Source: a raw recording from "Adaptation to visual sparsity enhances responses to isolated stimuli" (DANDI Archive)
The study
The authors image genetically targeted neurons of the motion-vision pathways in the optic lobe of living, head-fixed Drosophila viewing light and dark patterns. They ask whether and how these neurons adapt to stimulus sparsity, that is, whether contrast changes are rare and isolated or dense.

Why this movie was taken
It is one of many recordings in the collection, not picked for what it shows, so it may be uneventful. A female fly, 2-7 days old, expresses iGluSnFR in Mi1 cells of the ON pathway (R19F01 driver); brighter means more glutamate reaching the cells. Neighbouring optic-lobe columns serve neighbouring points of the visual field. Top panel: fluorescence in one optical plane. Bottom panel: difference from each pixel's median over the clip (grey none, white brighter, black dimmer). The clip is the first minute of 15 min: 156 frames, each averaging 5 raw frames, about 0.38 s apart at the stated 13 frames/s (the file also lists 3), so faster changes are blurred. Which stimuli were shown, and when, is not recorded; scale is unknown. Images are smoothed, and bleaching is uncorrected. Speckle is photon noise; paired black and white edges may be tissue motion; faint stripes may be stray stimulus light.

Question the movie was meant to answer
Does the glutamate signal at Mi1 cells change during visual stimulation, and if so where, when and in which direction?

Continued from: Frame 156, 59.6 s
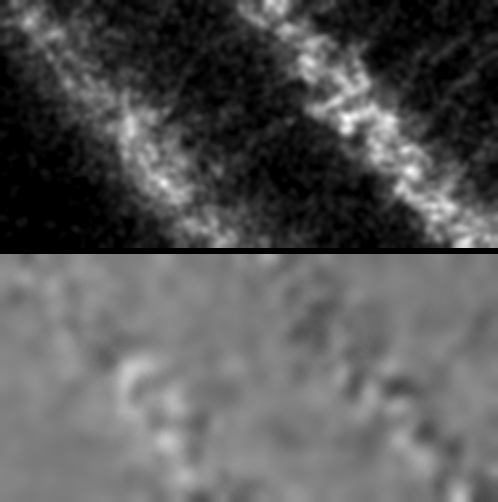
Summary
Mi1 neurons, one per medulla column, receive glutamate that iGluSnFR reports on their membranes in two bands, probably M1 (weaker) and M5 (stronger). From other work, this input falls in light and rises in dark, as L1 does (PMC6845231), so dimming can accompany ON excitation.

From 4.2 to 17.3 s the weaker layer's input alternates about every 2 s: lower columns dip by 10-21% at 4.2, 6.2, 8.1, 10.4, 12.3, 14.2 and 16.5 s, with rises between. The rhythm then stops. Four deeper losses of 30-40% travel along the layer in about a second each: upper to lower columns at 27.3-28.5 and 55.8-56.9 s, lower to upper at 38.1-39.6 and 46.5-47.7 s, with an overshoot behind each. Slower rises peak near 51.5 and 58.1-58.8 s. The stronger layer changes much less, often differently, including a slow decline at 33-38 s.

Other flies from the study show the same events in the same layer: the 2 s dips in four, the travelling losses in three, within about a second. The arbors shift far less than a band's width, and not in step with the dimming. Tissue movement is therefore not the main cause, and full recoveries exclude bleaching as one.

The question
Yes: the iGluSnFR signal at Mi1 changes in both directions, mainly in the weaker layer, and its timing, shared between flies, ties it to the visual program. The layer is low at 0 s, alternates until 17.3 s, is mildly raised at 18.1 s and is slightly raised at 59.6 s. Losses are deepest in the lower columns at 28.1 and 38.8 s and have reached the uppermost at 47.7 s. The stimuli are not recorded, so it is a guess that the 2 s rhythm is wide-field light and dark and that the waves are moving edges or bars. The dips show no clear trend in size, and adaptation to sparsity cannot be judged.

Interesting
1. The losses travel along the layer in either direction, and each stretch overshoots as it recovers. A bright edge or bar with darkness behind it, crossing the mapped columns, would do this (fairly sure that it is visual; less sure which stimulus). Aligning the clip with the stimulus record and repeating in darkness would test it.

2. The two layers diverge: the stronger one swings about a third as much during the 2 s rhythm, its far lower end often in the opposite phase, and it shows no wave of loss. Its glutamate sources may differ, with medulla neurons other than L1 contributing, or the sensor there may sit further from release sites (low confidence). Silencing L1 while imaging both layers would test this.

3. Rises lasting a second or more follow two of the travelling losses (51.5 and 58.1-58.8 s). They could be responses to darkening, or rebound release after light ends (low confidence; better focus is possible). Isolated light and dark flashes, repeated with L1 release blocked, would distinguish these.

